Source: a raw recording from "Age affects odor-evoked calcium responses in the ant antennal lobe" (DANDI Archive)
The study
The authors image odour-evoked calcium signals in the antennal lobe of living clonal raider ants (Ooceraea biroi), and ask whether odour coding differs between ants about two weeks old (nurse-like) and about two months old (forager-like). Ants received five general odorants, two alarm pheromones or paraffin oil solvent; odours were at 3% or 48%.

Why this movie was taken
It is one recording of that collection, not chosen for what it shows: a 61-day-old worker given 48% ethylpyrazine, a general odorant, triggered from 2.4 to 7.4 s. GCaMP6s in Orco-positive olfactory sensory neurons reports calcium in their axons in the glomeruli. Two-photon, right antennal lobe; up is lateral, right anterior (the picture may be rotated or mirrored). Top row: mean of 4 planes 25-70 µm deep; bottom: mean of 4 planes 85-130 µm deep; glomeruli outside these planes are missed. Left: fluorescence, contrast set separately for each row. Right: dF/F against the first 3 volumes (dark grey none, brighter a rise, black a fall). 40 volumes, 1.21 s apart, 0-47.18 s; 0.385 µm per pixel. Aligned in x and y only: depth shifts can cause flicker or mottling, and bleaching slow dimming.

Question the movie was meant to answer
Does calcium in the glomeruli change around the odour, and if so where, when and for how long?

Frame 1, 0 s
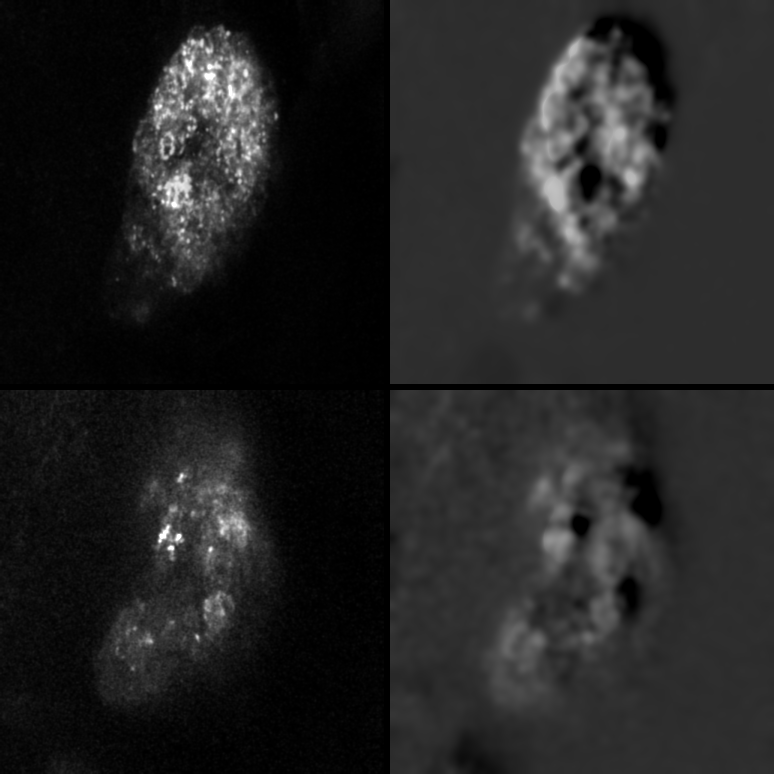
The ant's antennal lobe is at rest here, before any odour, with its sensory axons holding baseline calcium. Each Orco-positive olfactory sensory neuron has its cell body in the antenna and sends an axon to a glomerulus in this lobe. In insects generally, neurons with the same receptor converge on one glomerulus, where they contact projection neurons and local interneurons; ants have several hundred glomeruli, thanks to an expanded receptor family. When odour opens the receptor–Orco channels, spikes reach the terminals, calcium enters, and GCaMP6s brightens. The experiment will test which glomeruli ethylpyrazine recruits, and for how long.

The shallow planes show densely packed, granular axon terminals, some outlining ring-like glomeruli; the deeper planes show dimmer, separate glomeruli and a few bright clusters. Resting brightness mixes GCaMP level, terminal density and basal calcium, so it does not rank activity.

The dF/F maps are already uneven, but odour cannot be the cause, since it starts at 2.4 s. Widespread rises beside sharp falls along the anterior rim and around dark gaps suggest the brain shifted or changed depth during the three baseline volumes, which include this one. Bleaching or spontaneous activity may add to this. A real response should instead appear after onset, confined to particular glomeruli.

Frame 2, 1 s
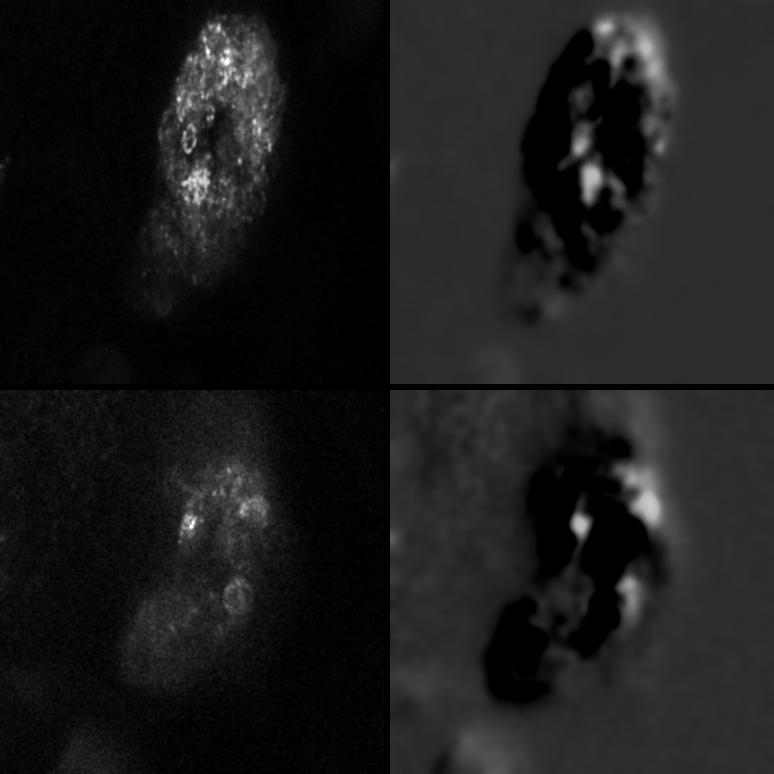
The whole antennal lobe has moved within the head, and the odour has not yet started. A ring-shaped glomerulus and the bright terminal cluster beside it travel together in the shallow planes, about 7 µm anteriorly and 4 µm laterally, more than the ring's own width. The deep glomeruli move slightly farther, about 8 µm anteriorly and 6 µm laterally. Calcium entry would brighten terminals in place, so this is tissue displacement. The deep cluster of bright spots also dims and changes shape, which suggests some change of depth.

The dF/F pattern has nearly inverted since 0 s: the anterior rim and central gaps rise while most of the lobe falls. This supports the earlier motion reading and does not show inhibition of the sensory neurons. The cause is not visible; contraction of head, antennal or gut muscles, or haemolymph pumping, could push the brain this way.

Because the baseline mixes these positions, later responses must be judged on recognisable glomeruli in the fluorescence.

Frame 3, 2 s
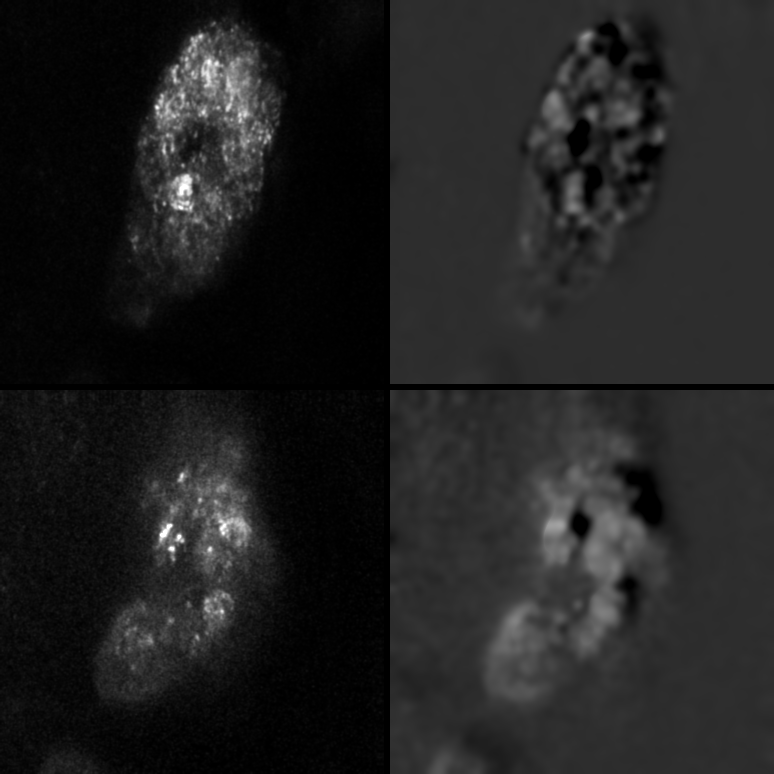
The antennal lobe has swung back posteriorly and medially, so the 1 s displacement was a brief excursion rather than a lasting drift. The deep ring glomerulus and the brightest shallow terminal cluster both make this return. Depth has not fully recovered in the shallow planes, where the ring glomerulus has shrunk to a faint, broken outline, while the deep planes again look much as they did at 0 s and the deep posterior cluster resolves into separate bright spots. The lobe therefore probably deforms, or moves partway through a scan. The quick reversal fits a transient muscle contraction or haemolymph pulse, though neither is visible.

The widespread deep dF/F rise, including the large posterior-medial territory, is not good evidence of odour-evoked calcium. All three baseline volumes average to zero change at each point, so places that were darkest at 1 s must rise at 0 s, 2 s or both. The anterior rim and gaps fall again for the same reason.

This volume begins about when the odour is triggered, and the vapour must still reach the antenna. No glomerulus brightens in a way that clearly separates activity from movement.

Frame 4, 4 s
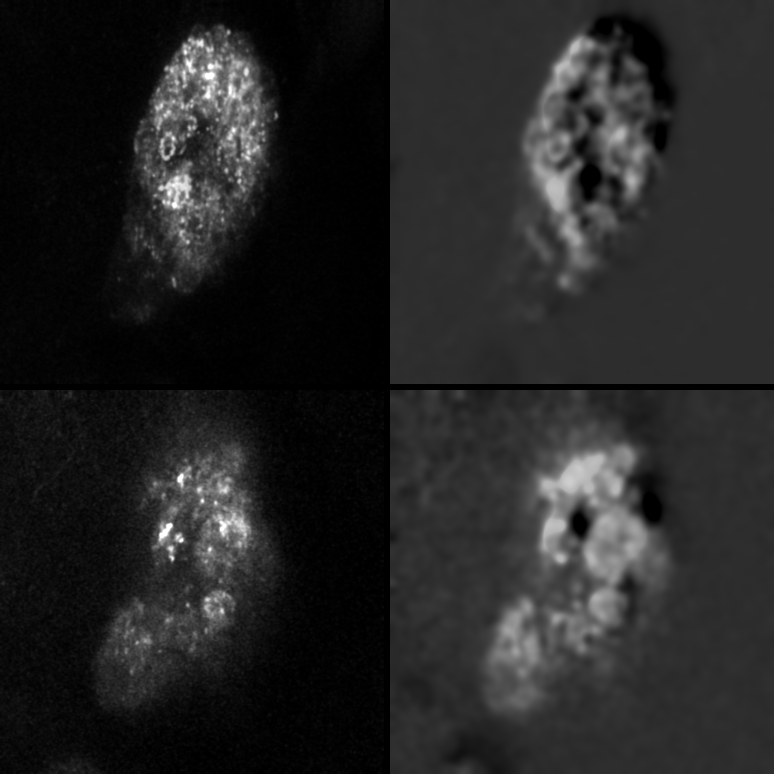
The antennal lobe settles at a new depth about one second after the trigger, and its deep glomeruli brighten together, so this is not yet a separable odour response. The lateral group gains most, about half again its 0 s level, but the large, rounded anterior glomerulus, the bright terminals at its anterior edge, the deep ring and the posterior-medial territory all rise by a similar fifth. Only the spotted posterior cluster stays level. Odour-evoked calcium could appear this soon, since transduction and spike conduction take only a fraction of a second once vapour reaches the antenna. However, in a steadier recording of this ant with the same odour, nothing brightens at this time.

The shallow planes have returned close to their 0 s appearance: the ring glomerulus is complete again and its bright neighbour is broader and more granular. The deep planes now match 0 s less well than they did at 2 s, which fits a depth offset in deep tissue. The dark anterior rim remains a baseline-motion effect, not inhibition. A rise in some glomeruli but not their neighbours, with depth held steady, would be better evidence.

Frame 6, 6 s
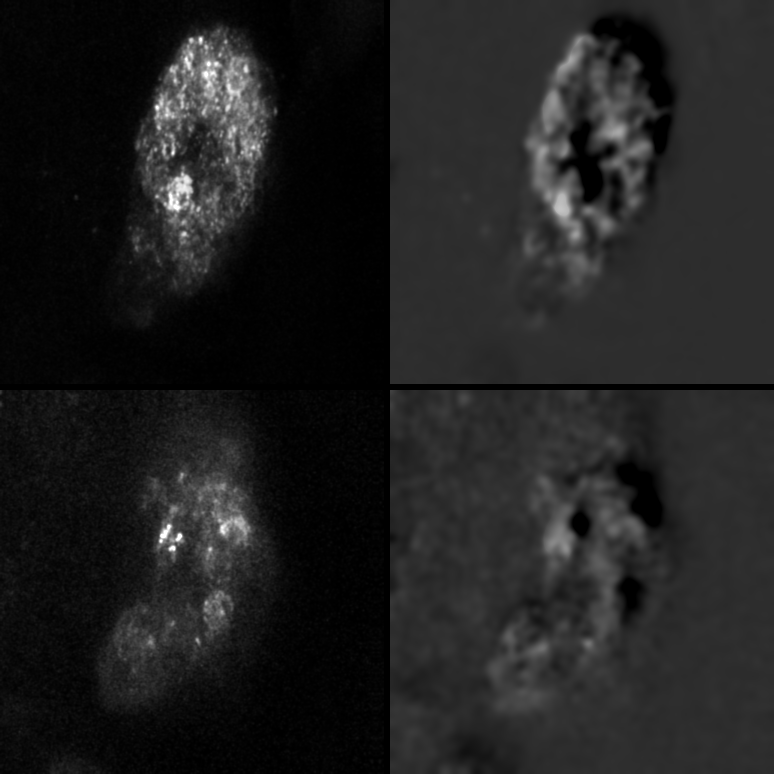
The deep glomeruli lose their raised signal while the odour is still being delivered, because the lobe has probably moved back near its baseline depth. At 5 s the lateral group has already dimmed, while the rounded anterior glomerulus, the deep ring glomerulus and the posterior-medial territory stay raised; by 6 s all have dropped to their 0 s levels or slightly below. Receptor adaptation could end calcium entry during a pulse, but would not also redraw the tissue.

Between 5 and 6 s the shallow ring glomerulus shrinks to a small, broken outline, as at 2 s, and the rounded glomerulus loses its outline, while the spotted cluster and deep ring hardly move sideways. The deep planes now look much as they did at 0 and 2 s. At this better-matched depth no glomerulus stands above its starting level, so the 4 s rise was probably mostly displacement, and any ethylpyrazine response is still too small to see. A small rise could be hidden by the slight overall dimming.

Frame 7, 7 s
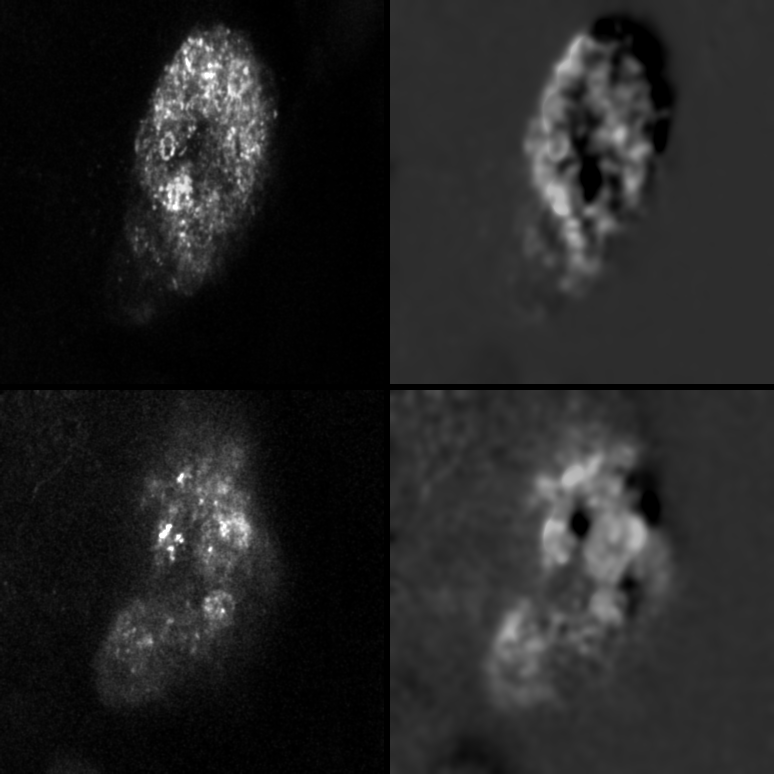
The deep glomeruli brighten again as the odour pulse ends, and most of this rise goes with another change of depth. The shallow ring glomerulus becomes complete again, the deep ring becomes rounder, and a faint strand outside the lobe comes into view in the deep planes. Calcium entry would not by itself bring in structures outside the lobe.

The rise is broad, spanning the lateral group, rounded anterior glomerulus, deep ring and posterior-medial territory. This second pairing with the shallow ring strengthens the depth explanation.

One place is starting to differ. The bright terminals at the anterior edge of the rounded glomerulus now stand about a tenth higher against their surroundings than before, whereas at 4 s they rose only in step with them. That could be the first calcium entry in axons responding to ethylpyrazine, although the difference is still small. The useful test is whether this edge keeps gaining on the neighbouring tissue while the shallow ring stays visible.

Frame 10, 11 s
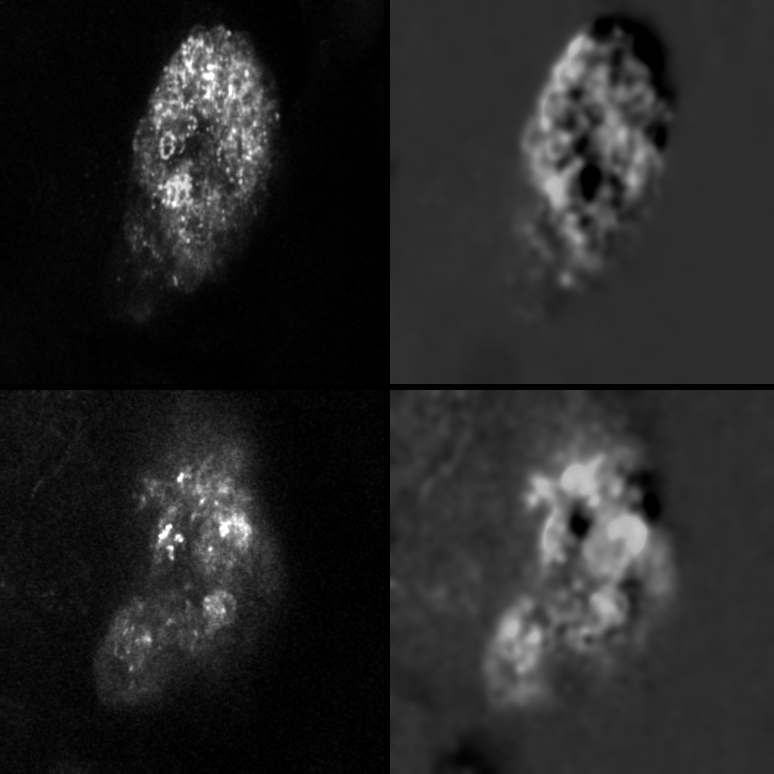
Sensory axons at the anterior edge of the rounded glomerulus are probably responding to ethylpyrazine, several seconds after the trigger. From 8 to 11 s this patch climbs to 35–45% above its 0 s level, while the rounded glomerulus's main body gains only about 15% and the spotted posterior cluster hardly changes. The patch keeps its fine pattern of terminals as it brightens, and the shallow ring glomerulus stays visible, so calcium entry explains it better than a new depth. The same patch also brightens slowly in a steadier recording of this ant with the same odour. Slow vapour delivery or weakly tuned receptors could explain the delay.

The signal's persistence after the pulse does not argue against a response. In this ant, 3-hexanone raises many deep glomeruli for well over ten seconds beyond the pulse, and fly sensory axons also show prolonged odour responses (PMC5960692).

The broad deep rise remains doubtful. A patch in the lateral group brightens at 10 s and holds, the deep ring looks less hollow and the posterior-medial territory grows spottier. A lasting depth offset from the baseline volumes probably explains most of this.

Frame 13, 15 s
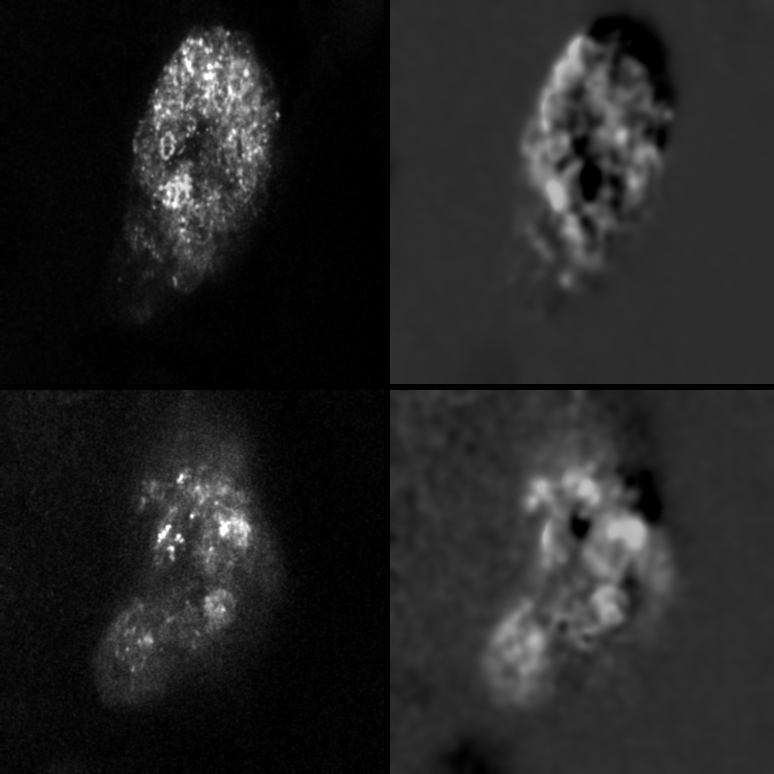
The probable odour response at the anterior edge of the rounded glomerulus holds almost eight seconds after the odour trigger closed, at about 35–40% above its 0 s level. It is still a fifth brighter against its surroundings than before the response. Meanwhile the lateral group loses part of its raised signal: its patch is strong through 12 s, drops at 13 s and stays smaller at 15 s. The rest of the deep lobe shows no clean return to baseline.

Deep tissue is probably shifting meanwhile. The strand outside the lobe fades and is gone by 15 s, and the deep ring glomerulus regains a rounder outline, although the shallow ring barely changes. The shallow ring alone is therefore an incomplete depth check. The lateral group's fade may belong to this shift. The anterior edge holds its lead through it, which is what sustained or slowly clearing calcium in those axons would do.

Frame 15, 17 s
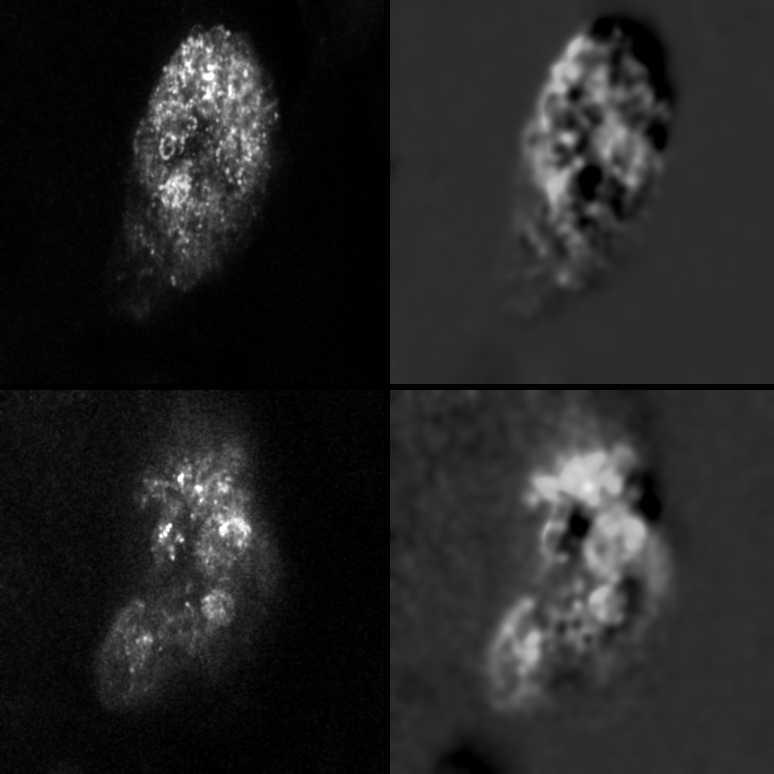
The deep planes now probably cut a different level of the antennal lobe, so the lateral group's renewed brightening, nearly ten seconds after the odour trigger closed, is not good evidence of fresh calcium entry. Its raised signal spreads at 16 s and merges into one strong patch by 17 s, as more terminals appear in the fluorescence. Over the same interval the posterior-medial territory gains a sharper posterior border, the spotted posterior cluster dims, and more of the rounded anterior glomerulus's body rises. The shallow ring also changes outline. Calcium could change brightness and reveal faint glomeruli, but would not by itself dim and redraw their neighbours together.

The probable odour response at the rounded glomerulus's anterior edge is losing ground: the edge becomes an arc and its lead over the surrounding tissue shrinks. Calcium may be clearing from those axons, although the depth change could contribute by raising the glomerulus's body.

Spontaneous or delayed firing could still add to the lateral group, since it gains most, but fluorescence from these planes alone cannot separate it from a local tilt or depth shift.

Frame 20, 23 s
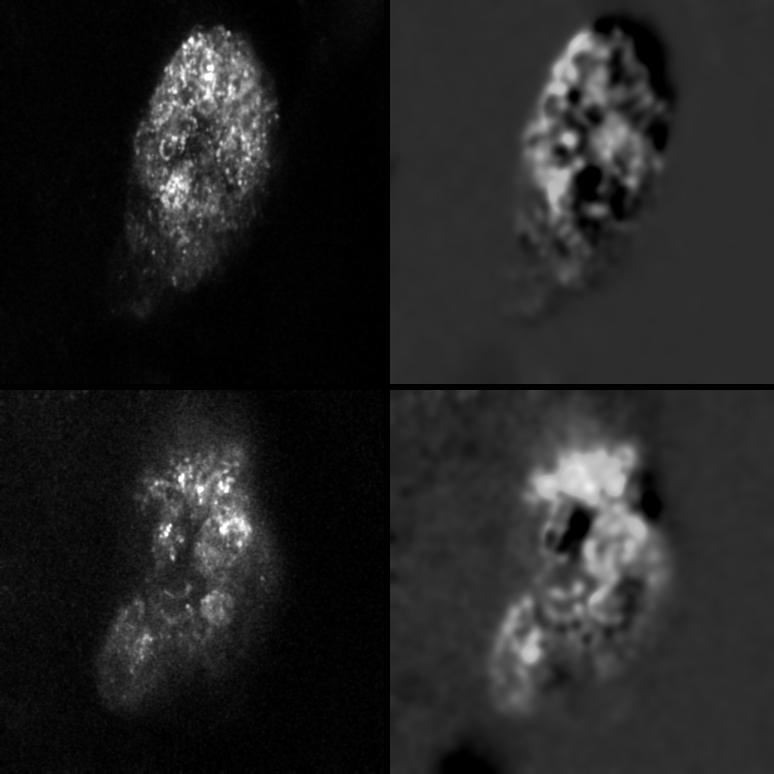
The antennal lobe probably shifts back toward its earlier depth and then overshoots into a different level, so the lateral group's swing more than ten seconds after the odour trigger closed still does not show odour-evoked calcium. Its raised signal shrinks abruptly at 18 s, partly recovers at 19 s, and becomes a broad, strong patch at 21–23 s. The spotted posterior cluster tends the other way, holding steady at 18–19 s and dimming again from 21 s, while the neighbouring dark gap enlarges.

Other glomeruli change form in step: by 21 s the deep ring glomerulus loses much of its filled rise and keeps mainly a curved edge, the rounded anterior glomerulus looks hollower, and the shallow ring lengthens. Such linked changes fit tissue moving through the imaging planes. The reversal at 18 s argues against purely slow drift. Intermittent firing of lateral-group axons could add to their signal, but nothing here ties it to ethylpyrazine.

The probable odour response at the rounded glomerulus's anterior edge fades further: by 21–23 s those terminals lead their surroundings by less than a tenth.

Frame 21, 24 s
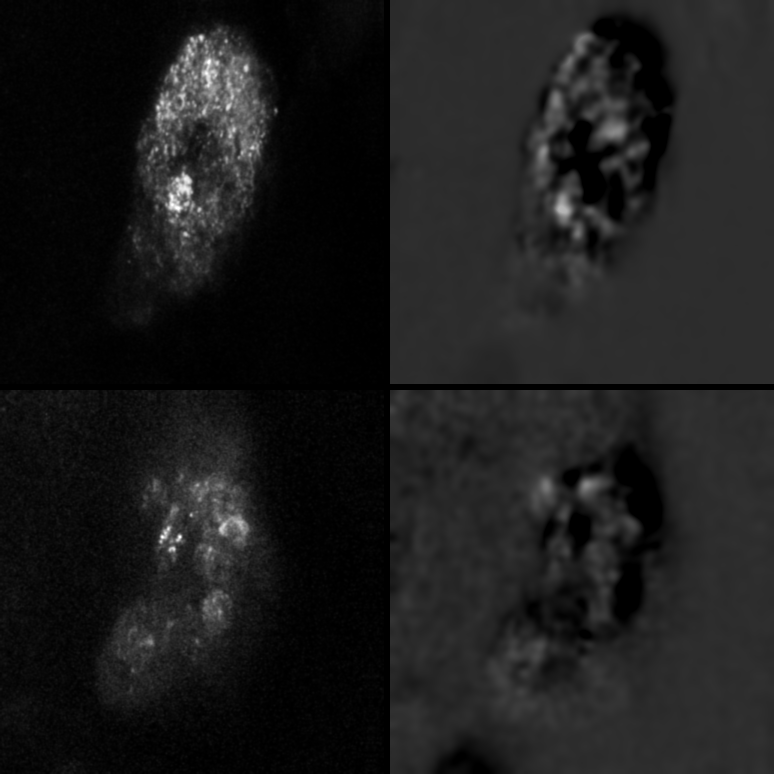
The antennal lobe has probably jumped back toward the depth it held at 6 s, and with it the deep glomeruli lose all their raised signal within one volume. The strong lateral patch breaks into two weak remnants beside areas below baseline, and the rounded anterior glomerulus's broad, granular disc fades, leaving a small ring at its anterior edge. That ring occupies the site of the probable odour response, so the edge is probably a separate, smaller glomerulus. In the shallow planes the ring glomerulus is lost and its neighbouring cluster becomes compact, whereas the spotted deep cluster sharpens into separate points.

Axons clearing calcium would dim without redrawing these outlines, and GCaMP6s would be slow to erase so large a signal in about a second. The broad rise since 7 s was therefore probably mostly a depth offset. At this depth the small anterior glomerulus stands no higher against its surroundings than it did at 6 s, which suggests its response has largely ended. The deep fall along the anterior margin likewise shows tissue leaving its baseline position, not inhibited sensory neurons. A fast jump suggests muscle contraction or a haemolymph pulse, neither visible.

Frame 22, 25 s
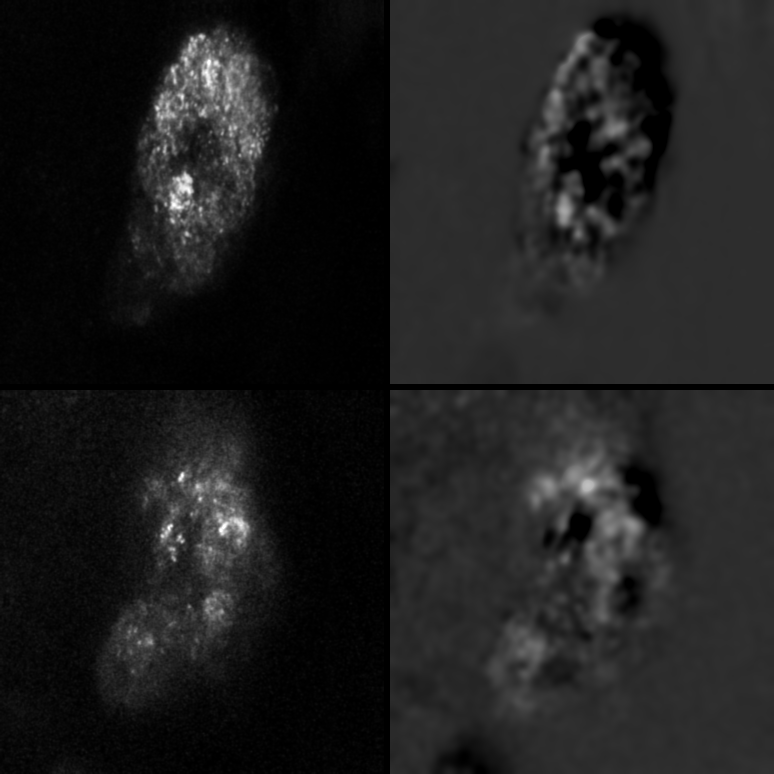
The deep antennal lobe probably moves partway back toward its raised-signal position, so the renewed dF/F rise, almost 18 s after the odour trigger closed, is poor evidence of sensory axons firing again. The rise is broad, spanning the lateral group, the rounded anterior glomerulus and the posterior-medial territory, while the strong fall along the anterior margin shrinks. Structures also change: the small anterior ring opens into an arc, the spotted posterior cluster stretches out, and a bright point lateral to it, dim at 24 s, stands out again. Calcium entry could light up a dim terminal, but would not alter so many outlines together.

The shallow planes barely change: the ring glomerulus stays missing and its neighbouring cluster stays compact. That supports the 15 s caution that shallow landmarks are an incomplete guide to deep movement. The lobe may be tilting or deforming, or, since planes in a volume are usually scanned in turn, it may have moved partway through the scan. Some lateral-group firing cannot be excluded.

